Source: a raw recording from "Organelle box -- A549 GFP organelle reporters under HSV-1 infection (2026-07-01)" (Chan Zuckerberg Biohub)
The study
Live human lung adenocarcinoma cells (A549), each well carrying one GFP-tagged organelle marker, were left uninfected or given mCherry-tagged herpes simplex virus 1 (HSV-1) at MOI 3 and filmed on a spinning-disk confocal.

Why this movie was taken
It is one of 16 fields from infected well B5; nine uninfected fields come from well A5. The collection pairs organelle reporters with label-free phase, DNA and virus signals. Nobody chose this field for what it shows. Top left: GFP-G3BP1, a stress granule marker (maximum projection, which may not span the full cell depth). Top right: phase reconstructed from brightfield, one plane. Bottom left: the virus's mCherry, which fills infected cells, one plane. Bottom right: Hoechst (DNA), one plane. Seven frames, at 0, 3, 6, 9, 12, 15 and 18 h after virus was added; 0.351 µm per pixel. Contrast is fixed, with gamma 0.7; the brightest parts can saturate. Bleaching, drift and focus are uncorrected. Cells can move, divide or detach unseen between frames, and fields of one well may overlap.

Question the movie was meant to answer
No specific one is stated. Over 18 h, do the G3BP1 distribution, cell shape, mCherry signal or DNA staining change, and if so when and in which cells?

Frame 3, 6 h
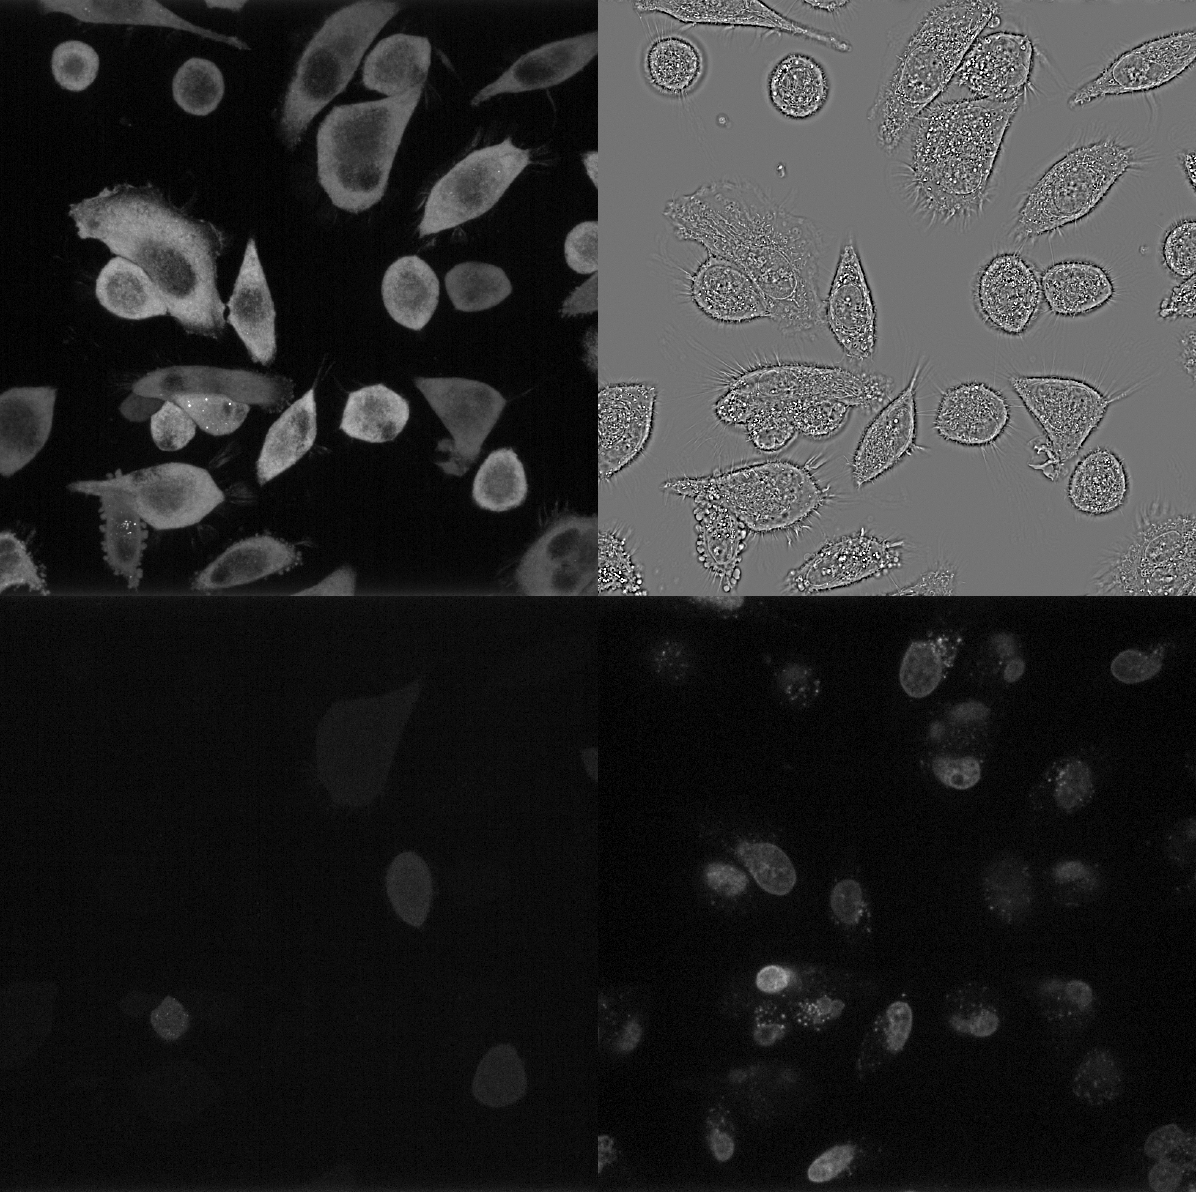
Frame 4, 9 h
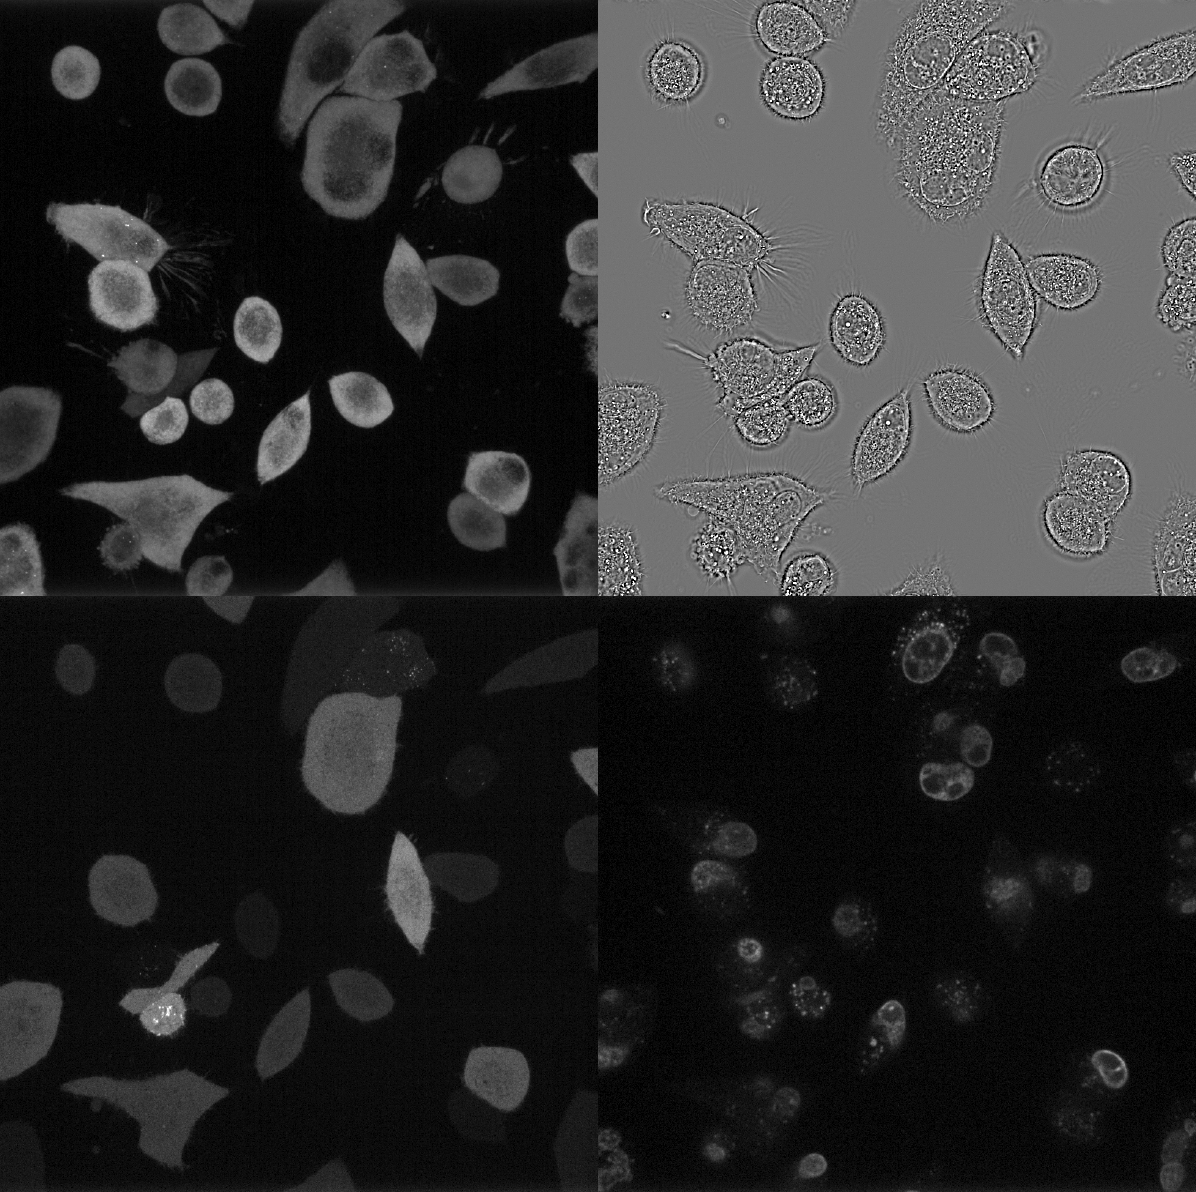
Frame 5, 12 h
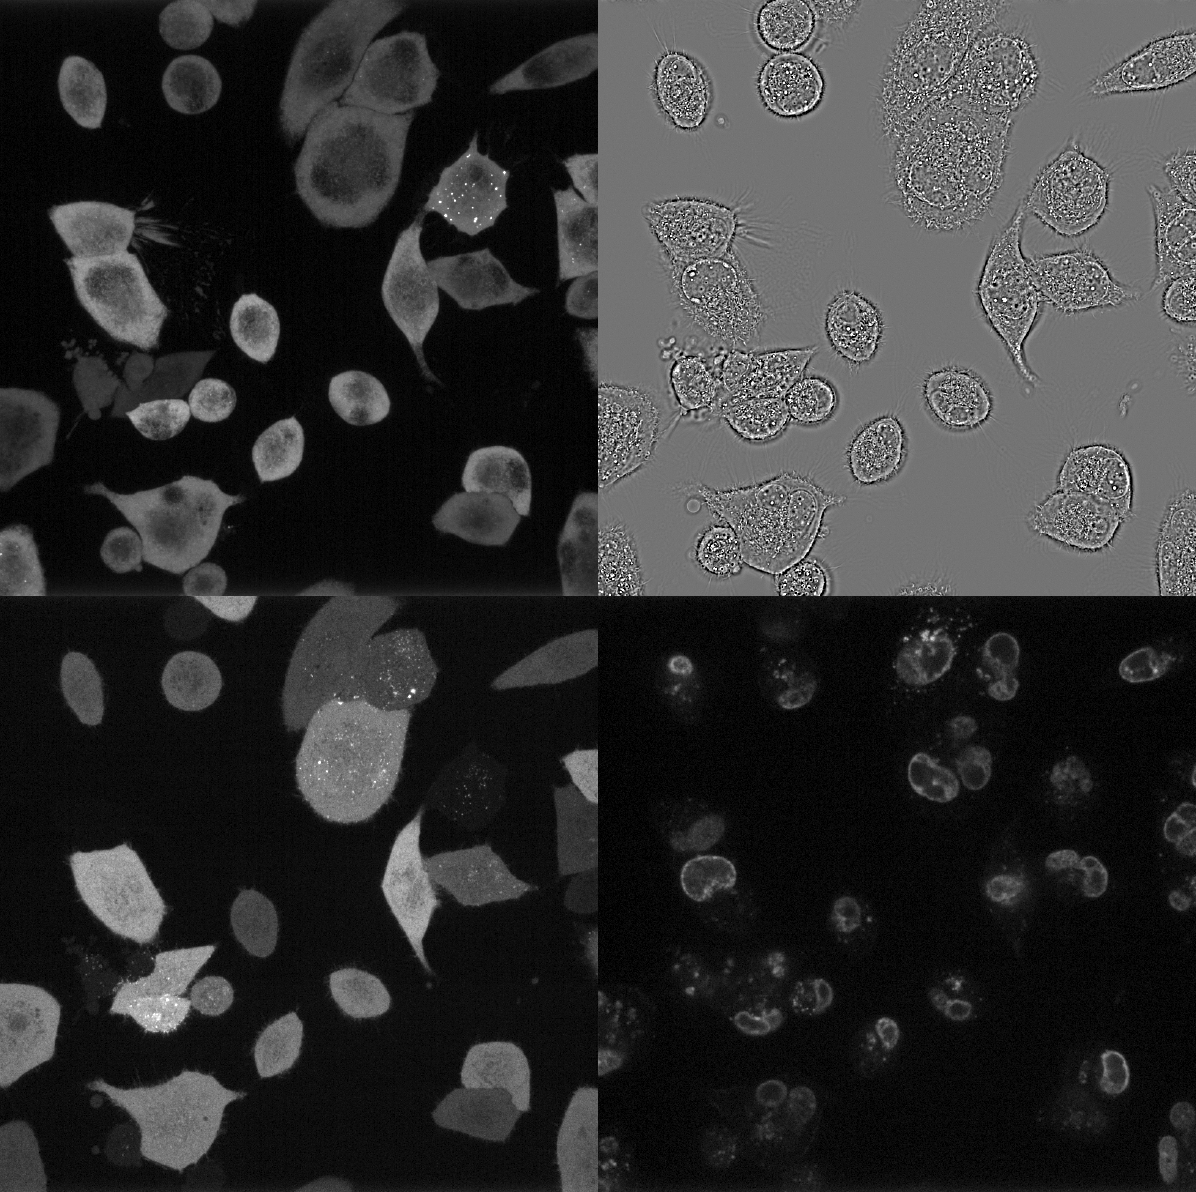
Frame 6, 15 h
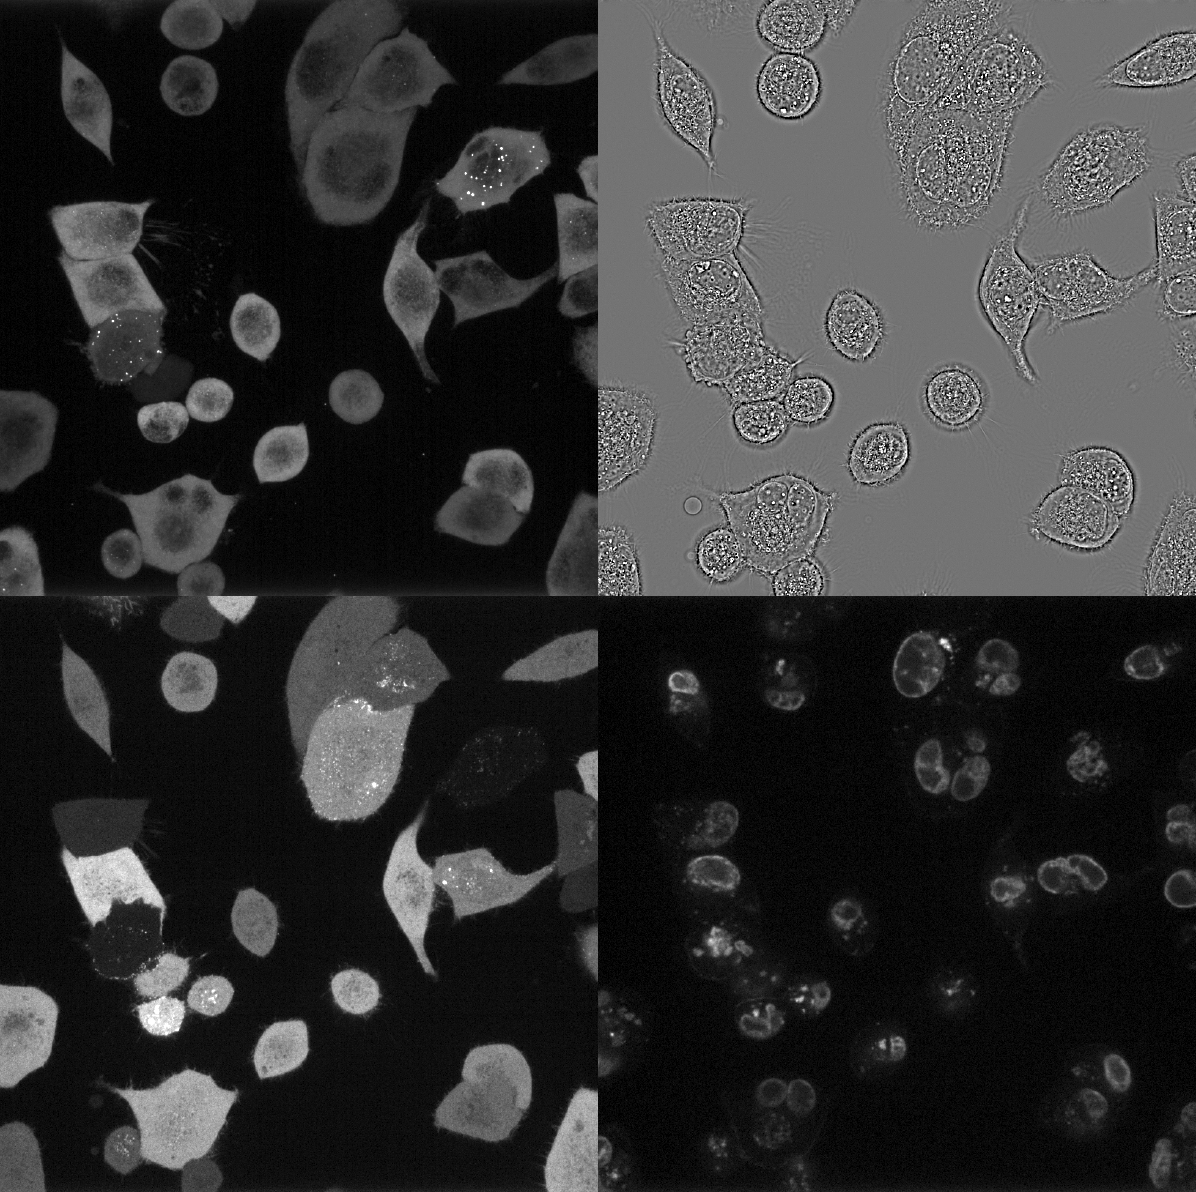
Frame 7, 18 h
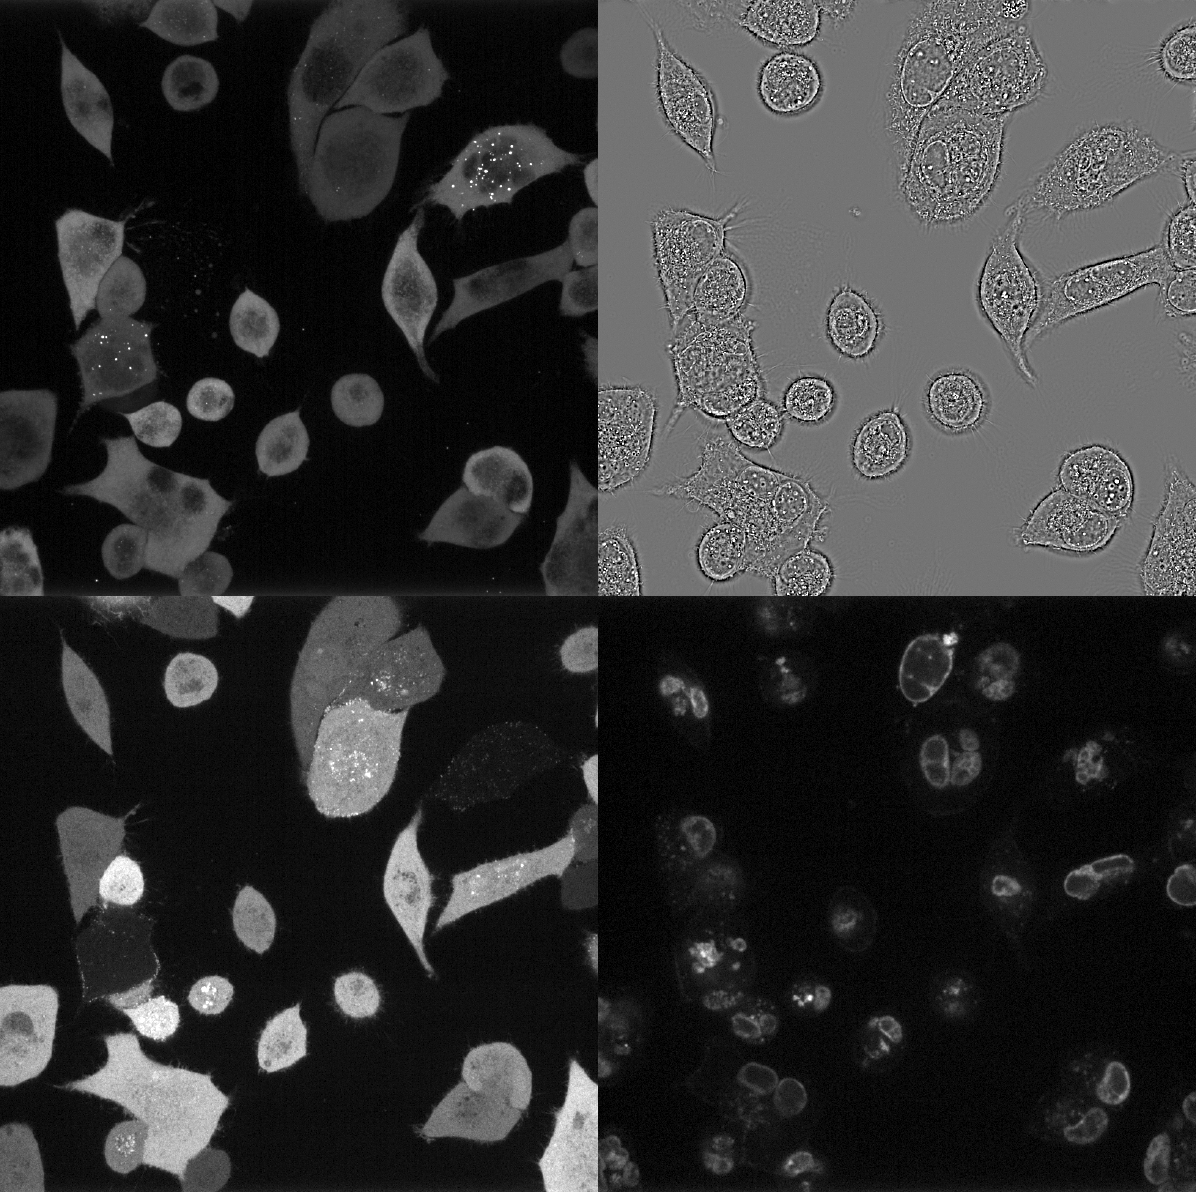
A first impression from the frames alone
Persistent bright G3BP1 granules mark cells whose viral expression stays low while neighbours brighten. Frames: one cell holds bright G3BP1 puncta from 12 h and the other from 15 h. Both keep them to 18 h, with even, weak mCherry that hardly rises, while most cells strengthen and keep G3BP1 diffuse. Knowledge: HSV-1 normally limits PKR-driven stress granules through vhs, ICP34.5 and Us11, so lasting granules are not expected in productive infection. Inference: these cells may be stalled or abortive infections in which translational arrest holds back viral protein. Alternatively, low expression may simply leave the granule response unblocked. Only two cells show this, one uninfected cell elsewhere also has granules, and some intermediate expressers hold sparse puncta.

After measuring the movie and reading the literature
Cells with G3BP1 granules lag in viral expression
In herpes-infected lung cells, the few cells with many bright dots of the stress protein G3BP1 mostly had little viral reporter (9 of 10 at 12 h, but only 6 of 9 at 18 h); two such cells here stayed flat at a low level, yet others brightened with dots present or lost them, so dots do not reliably mark a stalled infection.

The stalling claim has mixed tests, so those come first. Among cells starting with low mCherry, those rising 1.3-fold or less were 1 of 2 granule-rich against 1 of 34 granule-poor at 12-15 h, and 2 of 4 against 4 of 14 at 15-18 h; neither is significant, and the pooled p of 0.036 rests on a cut chosen afterwards and on repeated cells. Translation and granule composition cannot be tested here.

What is seen is solid. The upper-right cell has no puncta when round at 9 h, then 22, 20 and 29; its mCherry stays at 28-30 while the field median climbs from 49 to 266. The left cell has 15 puncta at 15 and 18 h, with mCherry 49 then 52; its earlier history is unclear. The puncta have no matching mCherry signal. GFP is projected and mCherry is one plane, which could blur values but hardly create discrete dots.

Across four infected fields, granule-rich regions fall in the lowest mCherry third in 9 of 10 cases at 12 h, 7 of 8 at 15 h and 6 of 9 at 18 h. This survives within-field permutation, a relative-contrast threshold at 12 and 15 h, and splitting by GFP brightness. It is uneven: B_5_11 supplies most cases, and without it and the discovery field only two regions remain at 12 and at 15 h, and 1 of 3 at 18 h. Most low-mCherry regions have no granules. Two control fields hold one strong granule-rich cell, at 15 h only, and weaker groups.

Histories differ. One B_5_11 cell carries granules with mCherry at background and has lost them when mCherry appears. Of six followed granule-rich cells with low starting mCherry, three stay flat and three rise, including one going from 38 to 205 with 12-18 puncta, the first reader's own refuting case. A granule-free cell is also flat.

I favour low or late expression leaving the granule response unblocked (inferred, about 50%) over granule-linked arrest (about 25%). The dots need not be PKR stress granules: in wild-type A549, poly(I:C) produces small G3BP1 bodies through RNase L without PKR, and these dots are 0.6-0.8 um. Abnormal nuclei in both cells leave unrelated damage open.

The record has no paper. The nearest opened paper, PMC13431489, reports G3BP1 granules in HSV-1-infected HT1080 cells and lower translation with puncta. What remains is the same-cell comparison with a viral reporter, in few cells from one well. Next: the remaining fields at 10-15 min intervals, TIA1 and poly(A) staining, and PKR and RNase L knockouts.

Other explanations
1. Granule-linked translational arrest holds viral protein down (about 25%). For: 3 granule-rich cells stay flat (two here; B_5_11 40, 47, 49 at 12-18 h with 9, 21, 5 puncta). Pooled start-matched intervals with rise <=1.3-fold: 3 of 6 granule-rich, 5 of 48 granule-poor, p 0.036. Against: separately the intervals are not significant (12-15 h, 1/2 against 1/34, p 0.11; 15-18 h, 2/4 against 4/14, p 0.57); the cut was chosen after seeing the data and cells recur. Three granule-rich cells rise: B_5_10 38, 103, 205 with 12, 17, 18 puncta; B_5_11 40 to 121 with 8 then 5; B_5_12 85 to 185 above background with 6 then 5. A fourth, brighter B_5_11 cell rose 59, 255, 438 with 11, 8, 8. A granule-free B_5_12 cell is flat at 47, 48, 50. Translation was not measured.

2. The puncta are RNase L-dependent bodies rather than PKR stress granules (about 15% as the main account; compatible with either model). In wild-type A549, poly(I:C) produces small G3BP1 bodies independently of PKR; size fits, but no TIA1, poly(A) or RNase L test exists here.

3. Infection-independent stress or nuclear damage (about 10%). For: lobulated nucleus after rounding, nuclear fragments in the left cell, one uninfected cell with about 20-31 puncta at 15 h only. Against: many granule-rich B_5_11 cells have near-normal nuclei. Nuclear form was not scored.

4. Pure imaging artefact (<3%).

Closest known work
Nearest: PMC13431489 (opened). GFP-G3BP1 HT1080 cells with HSV-1 at MOI 1; granule-positive cells increase at 24 and 36 h; lower translation (OPP) correlates with G3BP1 puncta; reduced by PERK inhibition and STING loss. Same: granules in HSV-1 infection, linked to lower translation. Left as new here: A549, 6-18 h, and granules compared with a viral reporter in the same live cells.

Others opened:
- PMC6570482: antiviral programme starts in a rare abortively infected subset. Same logic; no G3BP1 granules in the passages read.
- PMC4810271: review; no granule accumulation with HSV-1 F and KOS, late granules with vhs-defective strains.
- PMC6821131: vhs mutants trigger PKR and stress granules in restrictive cells.
- PMC11083458: VZV and MDV vhs homologues induce G3BP1 granules; HSV-1 vhs depletes cytoplasmic poly(A) RNA instead.
- PMC9327678: no PABPC1 cytoplasmic foci with vhs-GFP virus.
- PMC7008361: small RNase L-dependent G3BP1 bodies in wild-type A549.
- PMC9925369: searched for HSV-1; nothing relevant.
Not opened: Burgess & Mohr 2018 and Finnen 2014, seen only as citations.

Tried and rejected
Tests that came out against, or could not be run:
- Granule-specific stalling: not significant in either interval alone; only the pooled post hoc cut reaches p 0.036.
- Association at 18 h outside B_5_11 and the main field: 1 of 3, p 0.32.
- Raw spot density does not separate infected from control wells (controls 1.5-3.2 per 1000 um2). Dense groups do better, but at the looser threshold controls also give groups of up to 8 core puncta plus the one strong cell of 31. Controls were scored by groups, not by segmented cells.
- B_5_10 and B_5_11 have groups at 6 h, before most cells show mCherry, so early granules may reflect entry or handling stress.
- Granule identity, translation, PKR, eIF2 and RNase L cannot be tested in these data.

Methods discarded: first detector caught edges and texture; one script returned nothing, rerun as checks. The a check printout was cut off, so relative-threshold results at 18 h were not seen.

Raw-data limits: GFP is a maximum projection and mCherry one plane, so projection can merge or miss puncta and a plane can understate mCherry in a rounded cell. That could blur single values; it is unlikely to create discrete puncta, or three equal mCherry readings in a cell that spread over 12-18 h. Fields may overlap, and infection is confounded with well.

